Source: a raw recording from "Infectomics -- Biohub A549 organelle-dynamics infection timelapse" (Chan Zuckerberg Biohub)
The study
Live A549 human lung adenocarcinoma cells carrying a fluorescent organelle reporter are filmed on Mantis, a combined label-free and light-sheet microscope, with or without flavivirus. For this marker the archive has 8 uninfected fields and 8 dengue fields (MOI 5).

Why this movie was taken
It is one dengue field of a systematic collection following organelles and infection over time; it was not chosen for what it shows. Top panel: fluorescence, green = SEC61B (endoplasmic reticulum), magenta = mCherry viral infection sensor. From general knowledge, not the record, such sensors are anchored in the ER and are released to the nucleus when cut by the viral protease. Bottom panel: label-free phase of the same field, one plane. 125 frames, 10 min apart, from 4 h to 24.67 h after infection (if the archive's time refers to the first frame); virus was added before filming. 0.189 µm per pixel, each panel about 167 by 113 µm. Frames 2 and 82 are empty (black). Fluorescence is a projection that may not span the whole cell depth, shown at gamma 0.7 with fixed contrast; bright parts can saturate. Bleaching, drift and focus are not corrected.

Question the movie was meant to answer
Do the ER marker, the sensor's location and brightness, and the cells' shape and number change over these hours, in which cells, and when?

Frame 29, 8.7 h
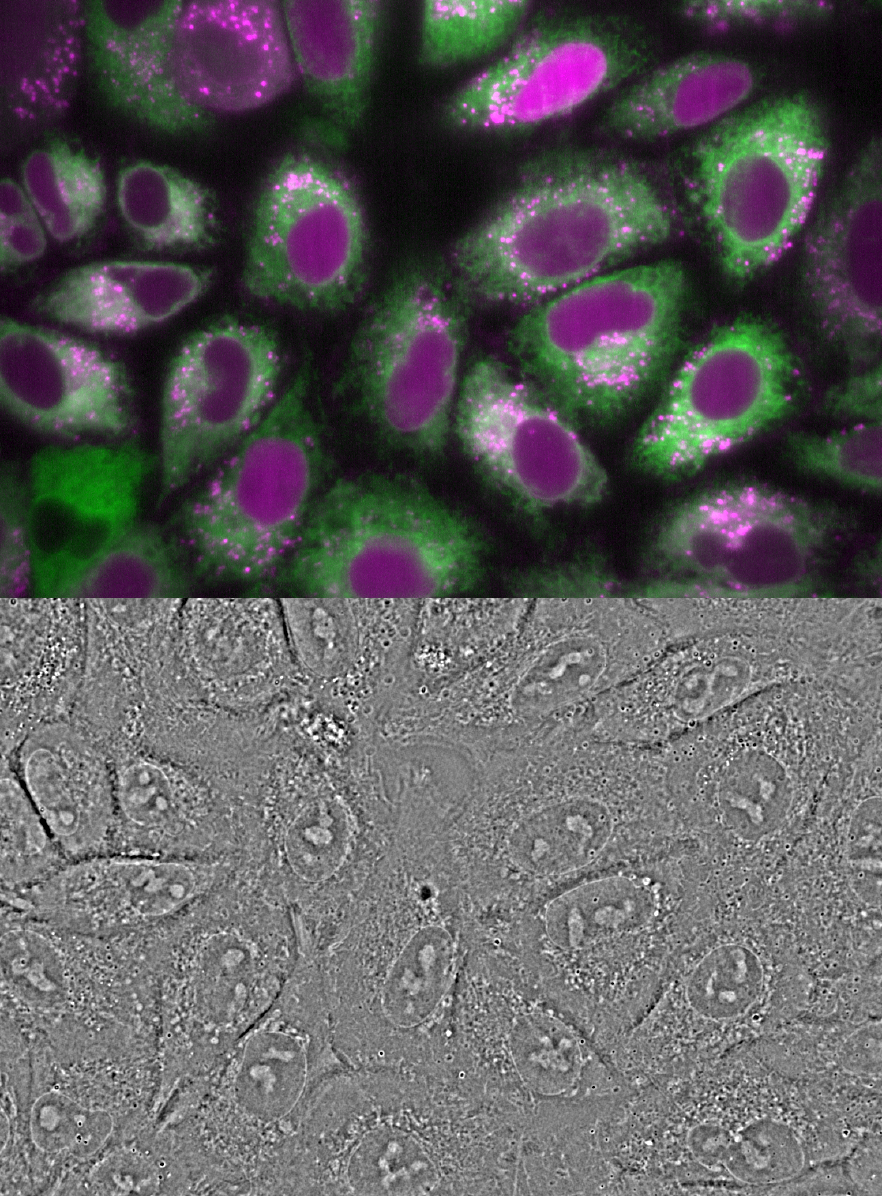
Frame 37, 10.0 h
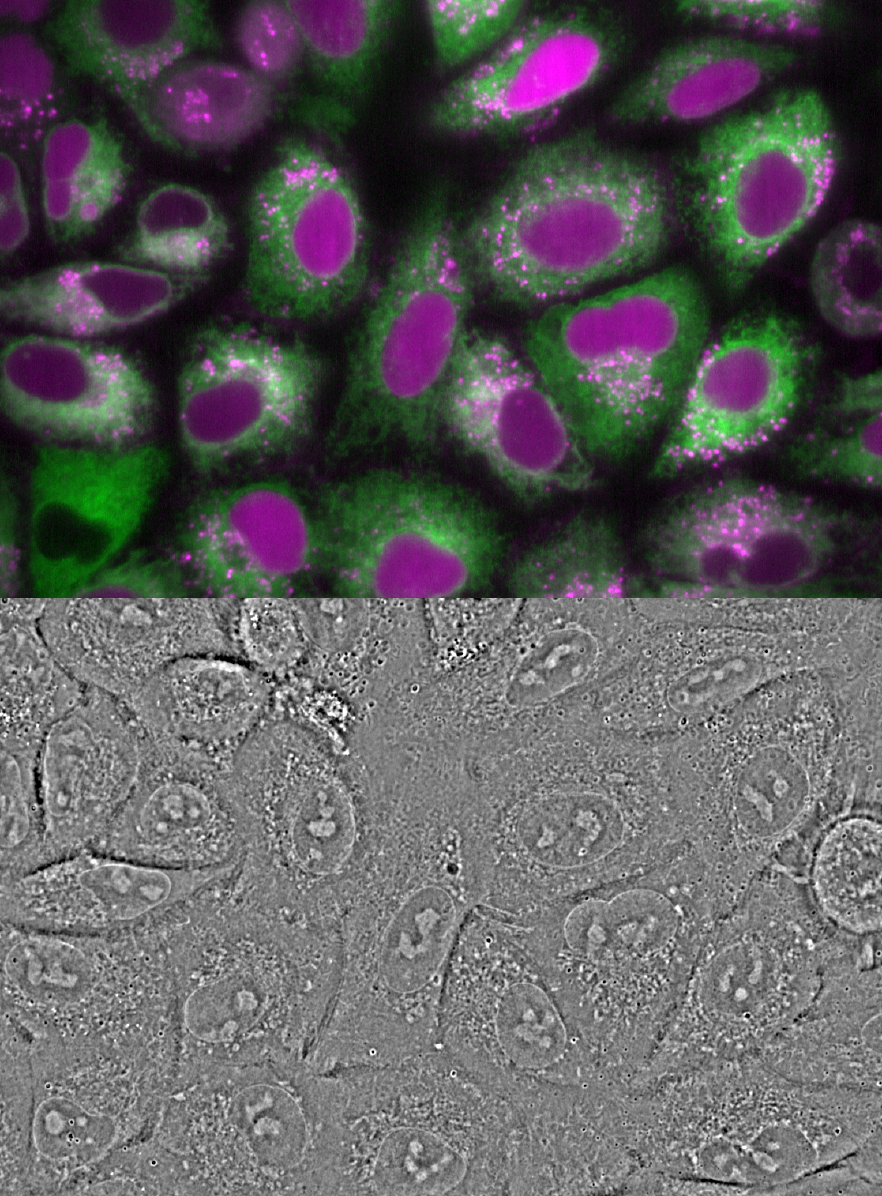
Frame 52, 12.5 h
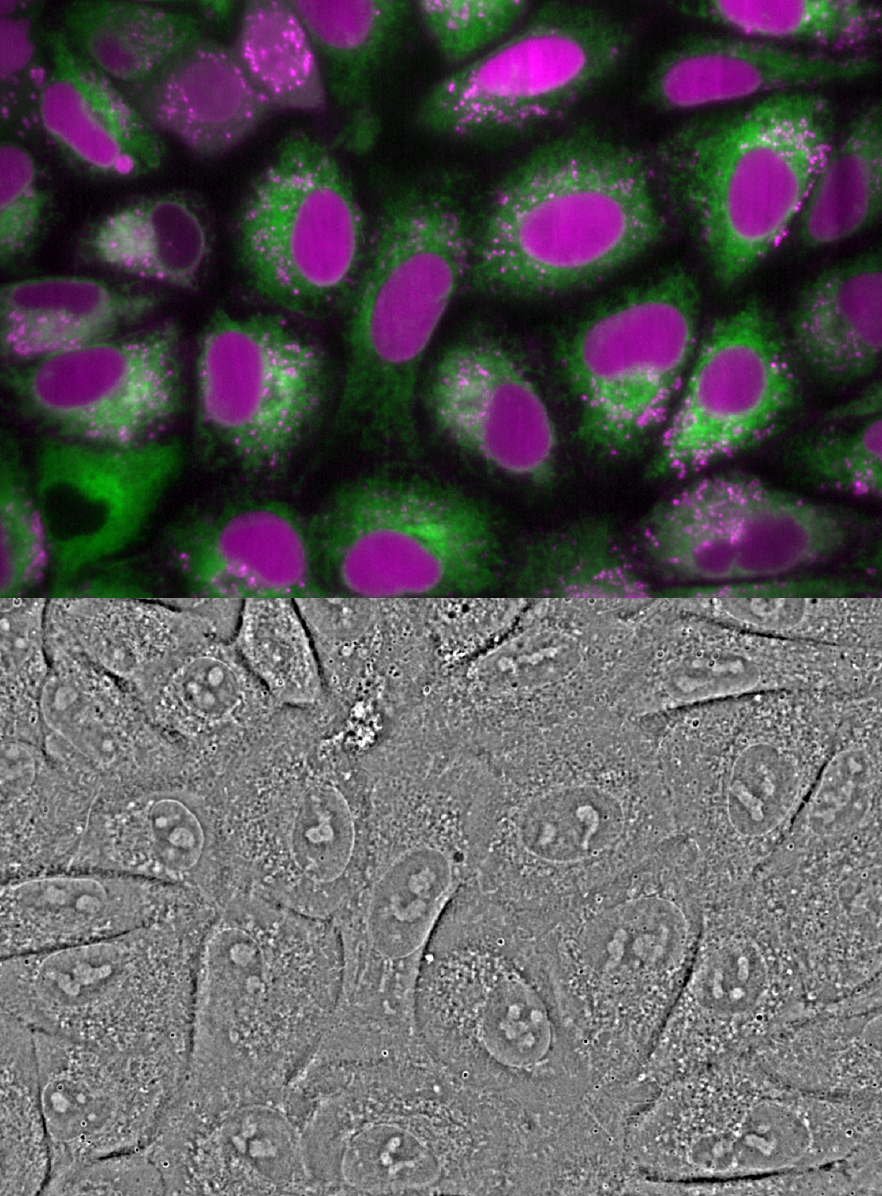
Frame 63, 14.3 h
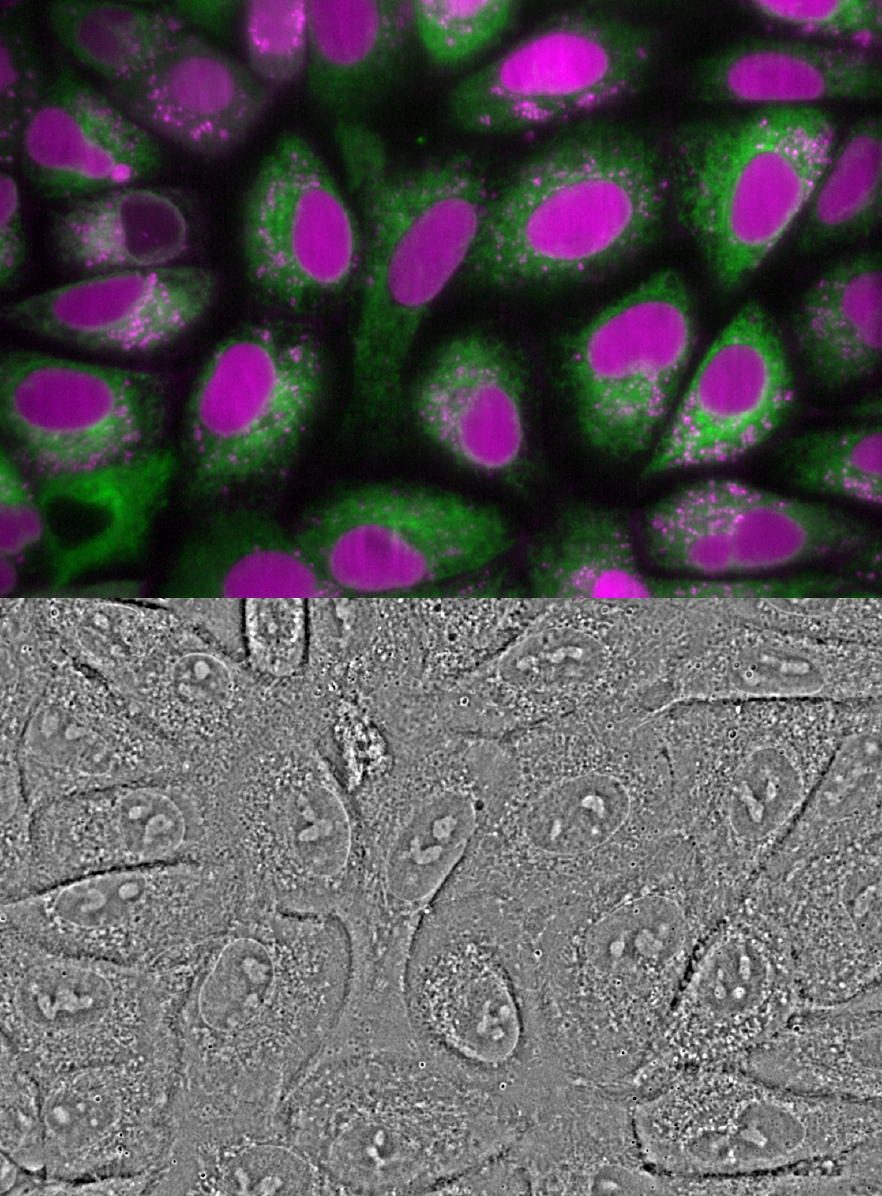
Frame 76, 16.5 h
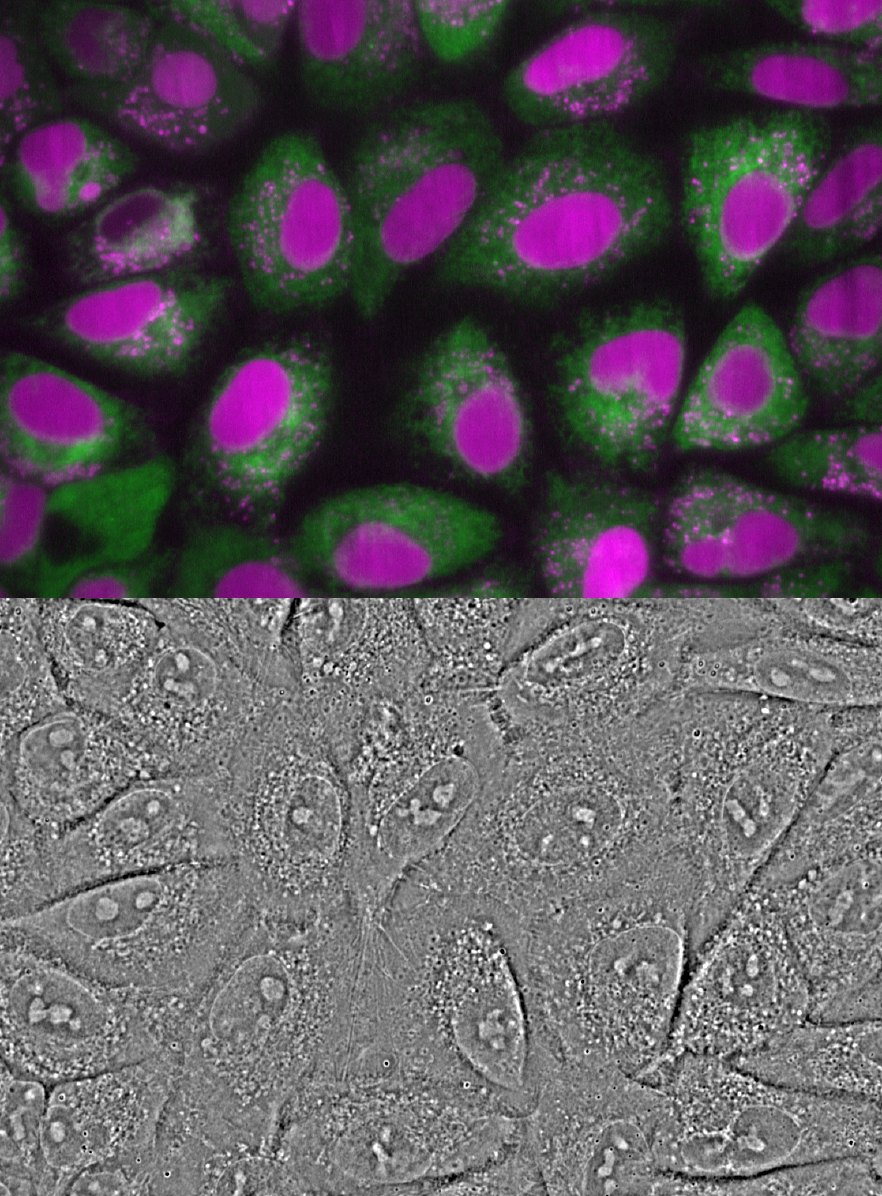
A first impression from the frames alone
Sister cells part ways: one fills its nucleus with sensor hours before the other. The contact sheets let both daughters be followed by position. The small cell that stays dark at 14.3 h is the upper daughter; the elongated cell that brightens from about 13.7 h appears to be its sister. The upper daughter fills only after about 17 h. The notes saw sensor puncta go mostly to the lower daughter but did not connect this to the later difference. The sisters share a parent, reporter insertion and division time, so a gap of about 3 h or more needs a cause acting at or after division. It could be unequal inheritance of viral genomes, replication-competent ER or sensor, or separate infection of each daughter. Both are still attached at 24.7 h, which fits late release going with survival. The lineage and timing come from the frames; the cause is inference.

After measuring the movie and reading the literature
Dengue sensor switches six hours apart in sisters
In one pair of sister lung cells in a dengue-treated culture, the infection sensor entered the nucleus about six hours later in one sister than in the other, although the late sister still held uncut sensor.

The cause of this event is untested: no viral RNA or protein is marked, the mother's infection state is unknown, and only one pair is clearly discordant.

What is seen is sound. A cell at the left divides at about 7.4 h. The lower daughter slides to the left edge and back, which could hide a swap, but every frame from 39 to 54 in fluorescence and phase shows one continuous two-nucleolus nucleus. She is the sister. Her nucleus begins to fill at 12-13 h; the upper daughter's stays flat until about 16 h and climbs at 18-19 h. The gap is 6.0 or 7.5 h at fixed thresholds and 4.3-5.5 h scaled to each cell; the nucleus-to-ER ratio passes 1 about 6 h apart.

The lower daughter inherited about 1.6 times the sensor, and the upper's ER patch was dimmer until 8.8 h. From 9.3 to 10.8 h it was brighter than her sister's, and that sensor stayed uncut for hours, then emptied as the nucleus filled. Supply was not limiting. Sampled uninfected nuclei stayed dark.

The projection may miss cell depth, and saturated puncta may bias the 1.6-fold figure, probably downwards. Neither can hold one nucleus dark for hours beside a filling neighbour in the same frames. Times come from hand-keyed discs, and fixed thresholds depend on each cell's sensor level.

How unusual is it? Of four sister pairs with low nuclear sensor when first measured, one has a gap of 4 h or more by every criterion; two begin 0.9 and 1.4 h apart, and one edge-cut pair is too noisy to time. Against a clean contrast, only one sister of the 0.9 h pair ever reaches 100 units, and the 1.4 h pair also differs in level. Seven unrelated, hand-picked cells differ by up to 5.5 h at 100 units and more than 5.7 h at 50 units. So the sisters differ about as much as strangers, or somewhat more, and ordinary cell-to-cell spread is not excluded. No frequency is claimed.

Uneven chance partition of few genomes, later infection of one daughter, and slow replication from an equal dose all fit. The suggested link of late release to survival is unsupported: both sisters survive to 24.7 h.

The record has no paper. The nearest opened work is PMC9640912, which times a similar reporter in dengue-infected single cells; its matched passages show no sister comparison. Adenovirus genomes divide equally and cell state biases A549 infection. What is left as new is one discordant flavivirus sister pair, worth little more than a prompt to score many.

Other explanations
1. Unequal sensor inheritance: real at birth (1.6x; upper ER dimmer until 8.8 h) but does not explain an N/C of 0.26 vs 2.42 at 15.5 h with uncut sensor present. About 5% as main cause.
2. Wrong sister or track swap: not supported by every-frame views over the risky interval. Under 2%.
3. Late daughter born uninfected and infected later: allowed. About 30%.
4. Few productive genomes split unevenly by chance: allowed; needs low productive copy number despite MOI 5. About 25%.
5. Slow stochastic replication or host antiviral/cell-cycle difference from equal dose: allowed. About 40%.
6. Ordinary cell-to-cell spread, which is the null for 3-5: 7 hand-picked main-movie cells (one binucleate) span 9.3-14.8 h at 100 units (pairwise 0-5.5 h, median 2.5 h) and over 5.7 h at 50 units. The sisters' gap is 7.5 and 6.0 h. Not excluded by one pair.
7. Bleaching, focus, gamma or projection: cannot by itself raise one nucleus and leave its neighbour dark for hours in the same frames.

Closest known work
Nearest: PMC9640912 (opened, passages read): ER-anchored NLS reporter plus ER marker, live DENV imaging every 20 min, translocation beginning about 8 h, per-cell half-maximum times. Terms mitosis, division, daughter, heterogene, variab gave no match, so no sister comparison seen. Left as new: the sister pair only.
PMC5850402 (opened): Zika NLS-GFP reporter in A549, first translocation at 8-9.5 h; mitosis named as a possible future use. Different virus, no sisters seen.
PMC6146703 (opened): incoming adenovirus genomes attach to chromosomes and split equally between daughters; a nuclear DNA virus.
PMC11542551 (opened): clonal A549 populations differ in adenovirus infection beyond technical noise, pointing to a transiently heritable state; predicts similar sisters, no live sister pairs seen.
PMC5826272 (abstract only): extreme heterogeneity of dengue/Zika RNA per cell.
PMC5671993 (abstract only): HSV-1 onset varies by more than 3 h between cells.
PMC10627821 (abstract only): early picornavirus replication rate is heterogeneous.

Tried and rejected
Whole-cell watershed for total sensor leaked into neighbours from f25 and collapsed from f30; only f22-24 used, so later whole-cell normalisation is missing and the N/C ratio uses local ER patches. Lower ER patch not sampled at f43-53 (edge and neighbour overlap). Top pair (born about 9.5 h) viewed, not measured: diffuse sensor and puncta obscure nuclei. Left pair born about 18 h not used: parent already released. Right-edge pair onset values are unreliable (first reading already near threshold). Other dengue fields: B2 wells not opened (listed as lacking the sensor).

